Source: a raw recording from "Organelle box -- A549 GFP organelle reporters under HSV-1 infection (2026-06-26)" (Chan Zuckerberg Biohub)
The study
Live human lung adenocarcinoma cells (A549), each well carrying one GFP-tagged organelle marker, are left uninfected or infected with mCherry-tagged herpes simplex virus 1 at MOI 3 and imaged every 3 h on a spinning-disk confocal. With this marker there are 9 uninfected fields (well A1) and 32 infected fields (wells B1, C1).

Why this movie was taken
It is one uninfected control field from well A1, for comparison with the infected wells; it was not chosen for what it shows. Top left: GFP-NPM1, a nucleolus marker, as the archive's maximum projection, which may not span the cells' whole depth. Top right: label-free phase, one plane. Bottom left: the virus's mCherry channel, one plane; no virus was added here. Bottom right: Hoechst (DNA), one plane. Scale 0.352 µm per pixel. Seven frames, at 0, 3, 6, 9, 12, 15 and 18 h after virus was added to the infected wells. Contrast is fixed, with gamma 0.7 on fluorescence, and the brightest parts can saturate. Bleaching, drift and focus are uncorrected. Cells can move, divide or detach unseen between frames. Fields of one well may overlap and are not independent replicates.

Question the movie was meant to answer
Without virus, do the NPM1 signal, the nuclei, and the number and shape of the cells change over 18 h, and if so how?

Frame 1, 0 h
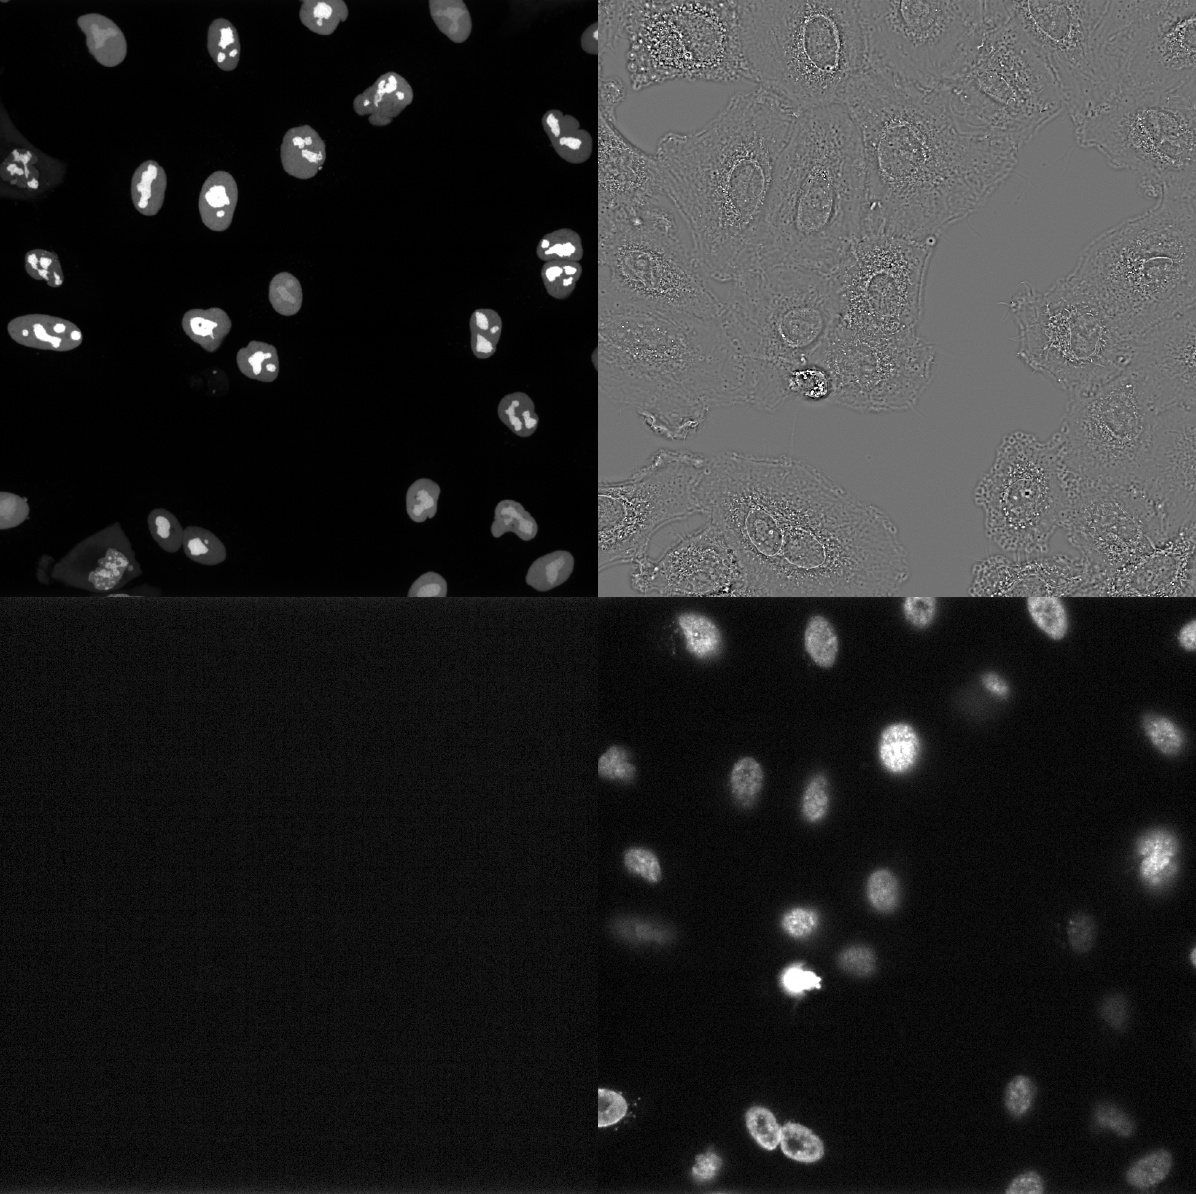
A549 cells are adherent lung carcinoma cells, and here they form spread, flattened sheets around a cell-free gap. GFP-NPM1 reports nucleophosmin, which is known from other work to concentrate in the granular component of nucleoli, where ribosomal subunits are assembled, while exchanging with a pool in the nucleoplasm. Nucleoli depend on ongoing rRNA synthesis and disassemble at mitosis, so their form is sensitive to stress, the cell cycle and, in the infected wells, herpesvirus. This field asks what they do without virus.

Most cells look like interphase cells with intact nucleoli: NPM1 fills one to several compact or lobed bodies above a dimmer nucleoplasm, and Hoechst shows oval nuclei. NPM1 level differs widely between cells, probably through unequal reporter expression. The mCherry channel is empty, as expected.

Not every cell is typical. Two, at the left edge and lower left, have many small nucleolar bodies in irregular nuclei and NPM1 in the cytoplasm; recent mitotic exit or stress could explain this. One large cell appears binucleate, its paired nuclei sharing one outline. Near the central cluster, a shrunken, refractile cell with intensely condensed DNA and almost no NPM1 is probably dying or dead, so some death precedes any treatment effect.

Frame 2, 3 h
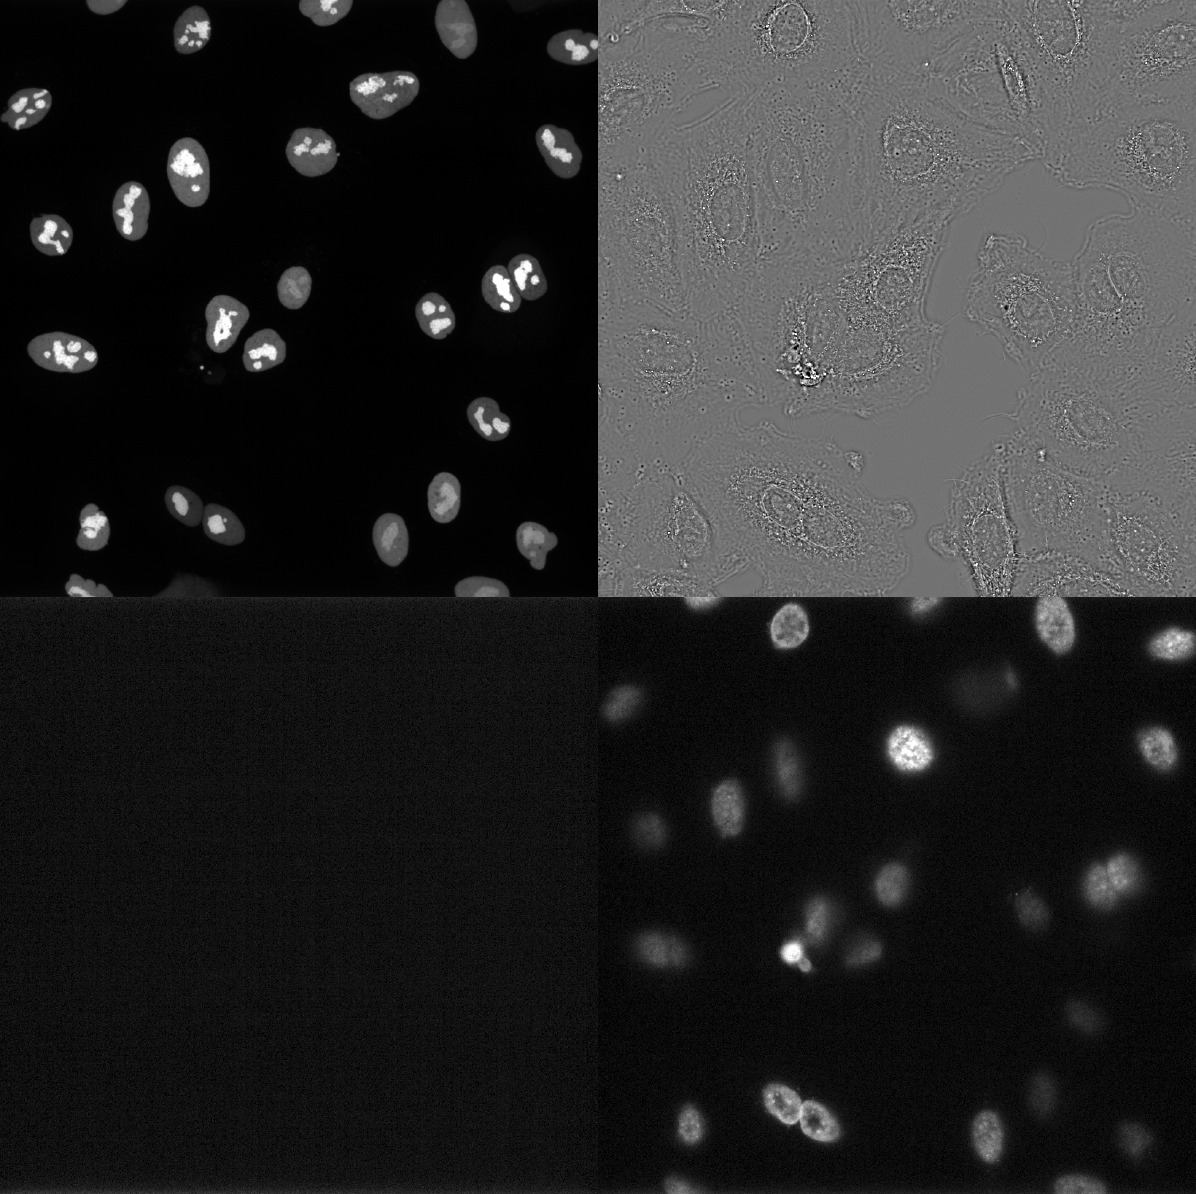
The untreated cells keep growing and spreading, and the two odd nuclei at the left edge and lower left now look more like cells leaving mitosis than stressed ones. Tracked by position, which is uncertain over 3 h, they have cleared NPM1 from the cytoplasm, and the lower-left cell's many specks have become one lobed nucleolus. That fits daughter cells reimporting NPM1 as small nucleolar bodies fuse. Another cell, cut by the lower edge, now has NPM1 spread through its visible cytoplasm where there was none at 0 h, so it is probably in or just out of mitosis, though its DNA is out of view.

Elsewhere nucleoli keep their compact, lobed forms while rearranging slightly. Several nuclei have broadened by 15 to 30%, probably flattening as their cells spread: the cell-free area has fallen from about 17% to 8% of the field, and its upper-left arm has nearly closed. Slightly dimmer nucleoli could reflect this flattening or bleaching.

The lower-left nuclear pair stays together, supporting binucleation, and a second pair near the right edge moves and turns as a unit. The dying cell's DNA is smaller with a separate fragment, consistent with apoptosis. The mCherry channel stays empty.

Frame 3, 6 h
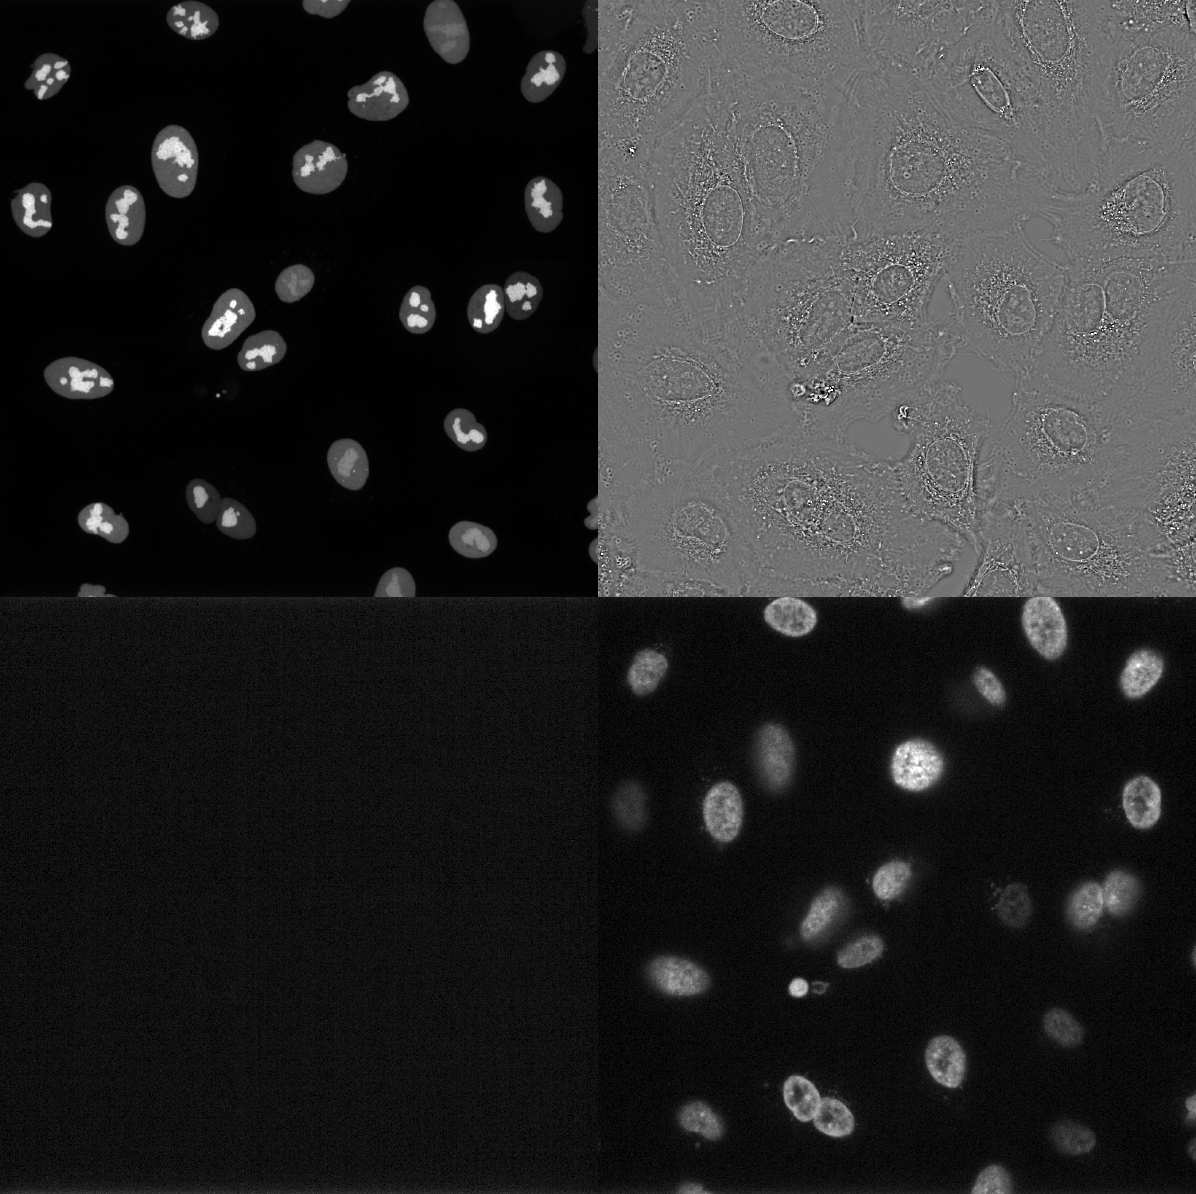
The untreated cells are closing the gap, mainly by spreading and migrating rather than multiplying: the cell-free area, about 8% of the field at 3 h, is now about 1%, a few small remnants between thin lamellae. A low-NPM1 cell near the lower edge has apparently crawled up into the gap, its nucleus travelling about 30 µm if the match by position is right. No condensed chromosomes are visible, but division has probably not stopped: a spiky cell cut by the edge at the upper right holds NPM1 throughout its visible cytoplasm, as expected once mitosis disperses nucleoli. Nuclei crossing the edges make counts unreliable.

NPM1 remains in compact, lobed nucleoli whose arrangement can be followed in many cells, which suggests nucleolar organisation survives as cells move. Small changes in outline probably reflect nuclear rotation and fusion or reshaping of these liquid-like bodies. Several nuclei look broader, consistent with flattening; sharper Hoechst texture is probably focus.

Both nuclear pairs still travel together. The apoptotic remnant has shrunk to a round DNA body with a faint fragment, without visible spread of death to its neighbours. The mCherry channel remains empty.

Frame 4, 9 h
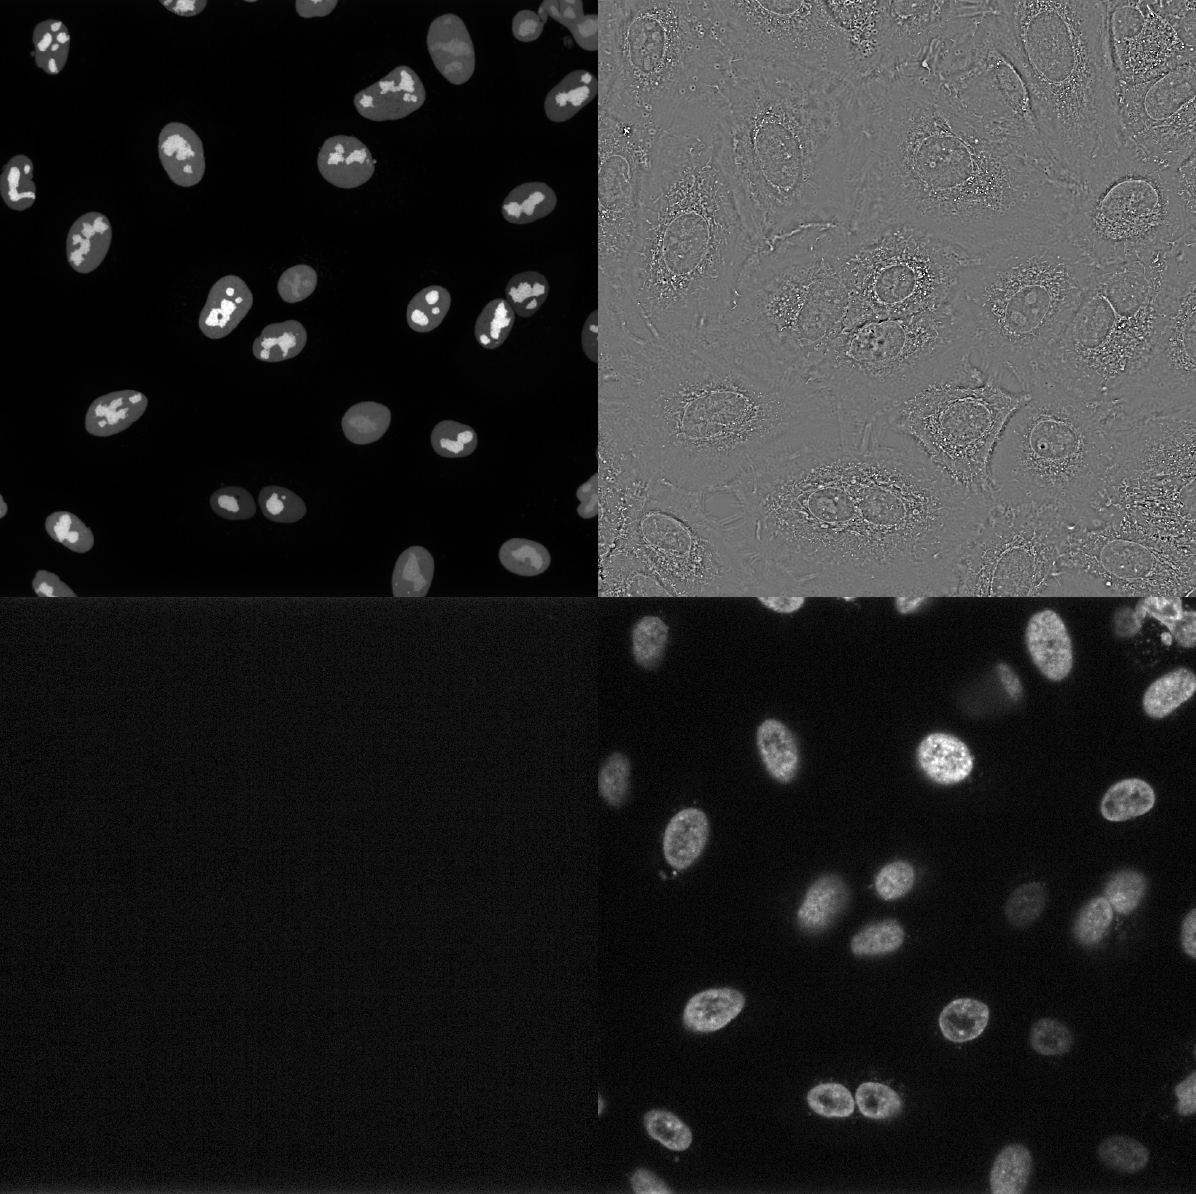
The untreated cells have almost completed gap closure: lamellae cover nearly all of the last cell-free remnants, with at most one opening under 10 µm across left at lower left. The low-NPM1 cell that entered from near the lower edge has spread into an angular form, its nucleus moving roughly another 16 µm. Other nuclei shift and turn by similar amounts, so migration continues within the sheet. No mitotic figure is visible.

NPM1 still marks compact, lobed nucleoli in most cells, with modest reshaping. In the low-NPM1 cell, the nucleolar signal has fallen by about a quarter since 6 h and barely exceeds the nucleoplasm, although a large Hoechst-poor area suggests a nucleolus remains; weak reporter expression or NPM1 redistribution could explain this.

The lower-left pair has rotated and separated slightly inside one apparent cell outline, still favouring binucleation, and the right-hand pair also stays together. A cell or cells with clustered, irregular nuclei and small DNA bodies have entered at the upper right, perhaps after abnormal division. The apoptotic remnant is no longer visible, whether detached, engulfed, out of the imaged planes or hidden over a neighbouring nucleus. The mCherry channel remains empty.

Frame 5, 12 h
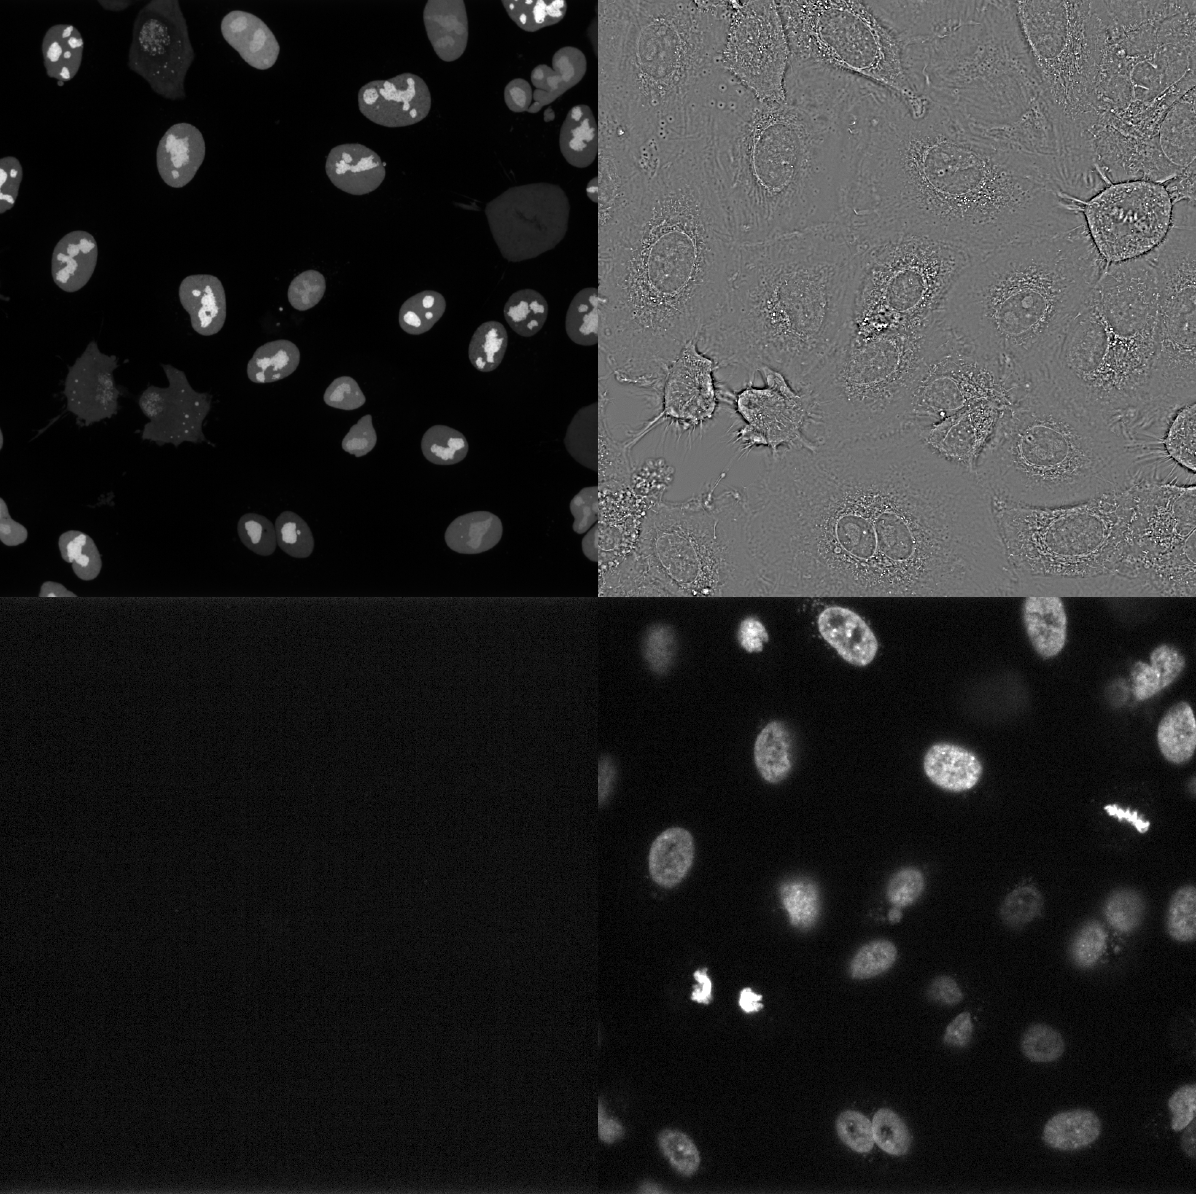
The untreated sheet is now clearly proliferating, with cells caught at successive stages of division. Toward the upper right, a rounded cell held by retraction fibres has aligned its chromosomes in a metaphase plate. Its NPM1 is diffuse because the nucleolus has disassembled; in other work, Cdk1 helps shut down rRNA synthesis as cells enter mitosis (PMC4449194). A second rounded cell with retraction fibres and diffuse NPM1, cut by the right edge, is probably mitotic too. At lower left, one nucleus at 9 h has become two condensed DNA masses in spiky, respreading daughters, in late mitosis. Their cytoplasmic NPM1 specks are probably nucleolus-derived foci. A cell near the top edge has clustered NPM1 specks over compact DNA, probably rebuilding nucleoli after division.

The low-NPM1 cell has apparently divided too: two small nuclei with distinct nucleoli occupy its place. Its weak nucleolar signal at 9 h may therefore partly reflect approaching mitosis.

Rounding has reopened a small gap at lower left. Granular debris with two NPM1 specks and a small DNA body now lies against a small central nucleus. It resembles the apoptotic remnant last seen at 6 h, so dead material probably persists among or inside living cells. Non-dividing cells keep compact nucleoli, both nuclear pairs stay together, and mCherry remains empty.

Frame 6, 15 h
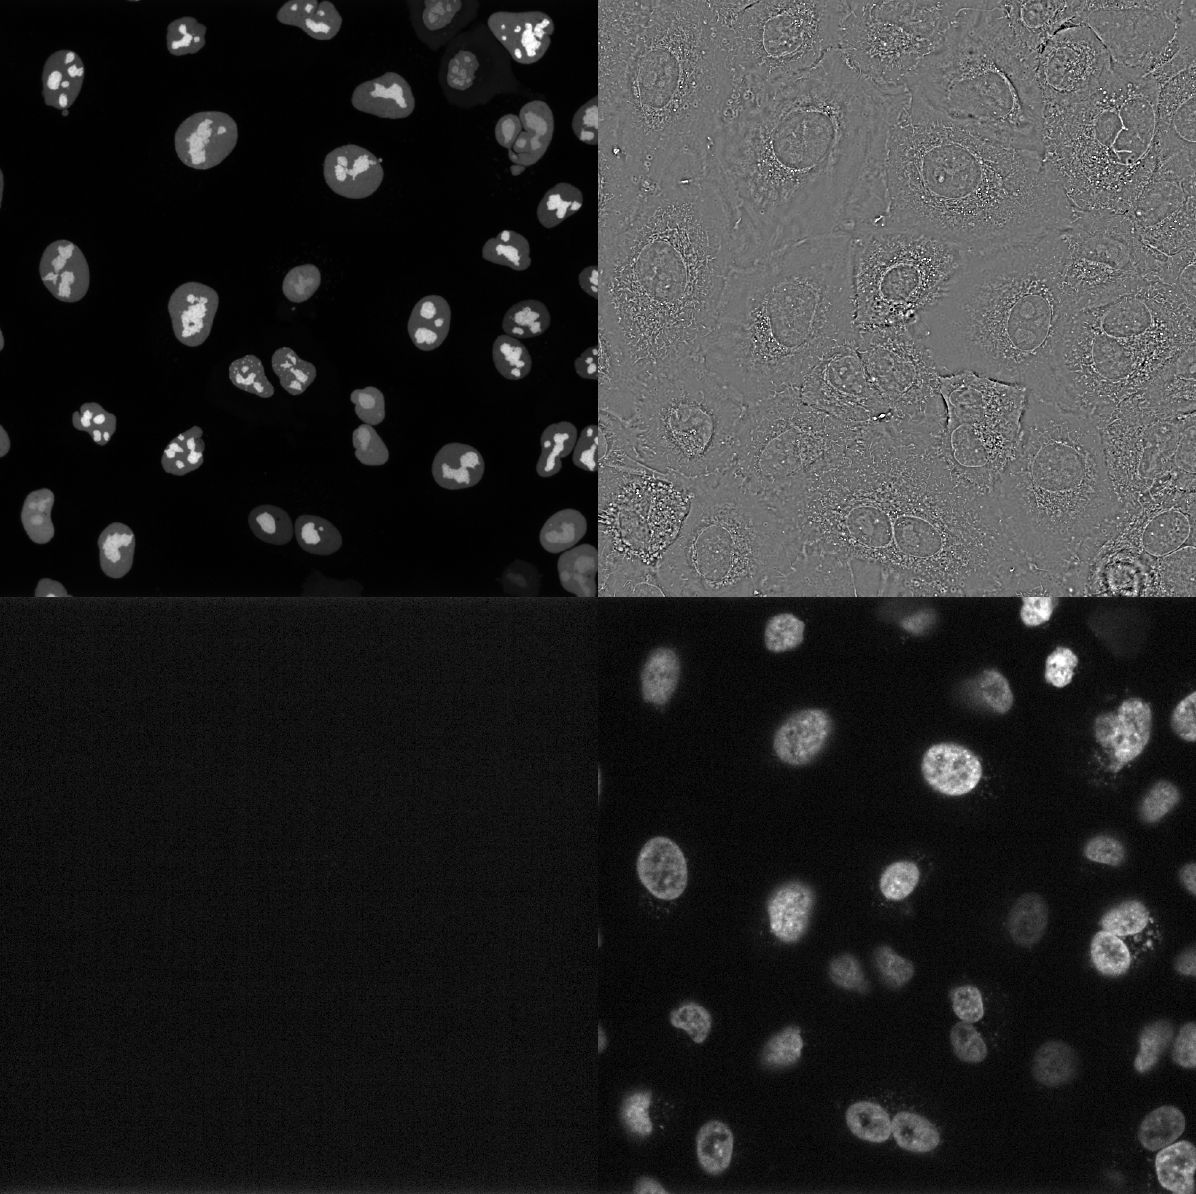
The untreated cells finish the divisions seen at 12 h and begin others, rebuilding nucleoli within one 3 h interval. By position, the lower-left daughters have flattened and decondensed their DNA, and their NPM1 specks have left the cytoplasm while several bright nucleolar bodies fill each nucleus. This supports NPM1 reimport and nucleolar fusion after mitosis. The metaphase cell is replaced by two small nuclei with compact nucleoli, and the rounded cell at the right edge has probably also divided.

New divisions are likely too: one nucleus near the centre is now two, each with many small nucleoli. At the upper right, two cells with compact DNA, cytoplasmic NPM1 and speckled nucleoli look like fresh daughters. At the lower edge, a cell cut by the frame now shows cytoplasmic NPM1 absent at 12 h and is probably dividing. A refractile, round, low-NPM1 cell at lower right could be mitotic or dying.

Respreading has resealed the lower-left gap. Long-standing interphase cells keep lobed nucleoli, and both nuclear pairs persist. The debris resembling the apoptotic remnant is fainter but still lies beside the small central nucleus. The mCherry channel stays empty.

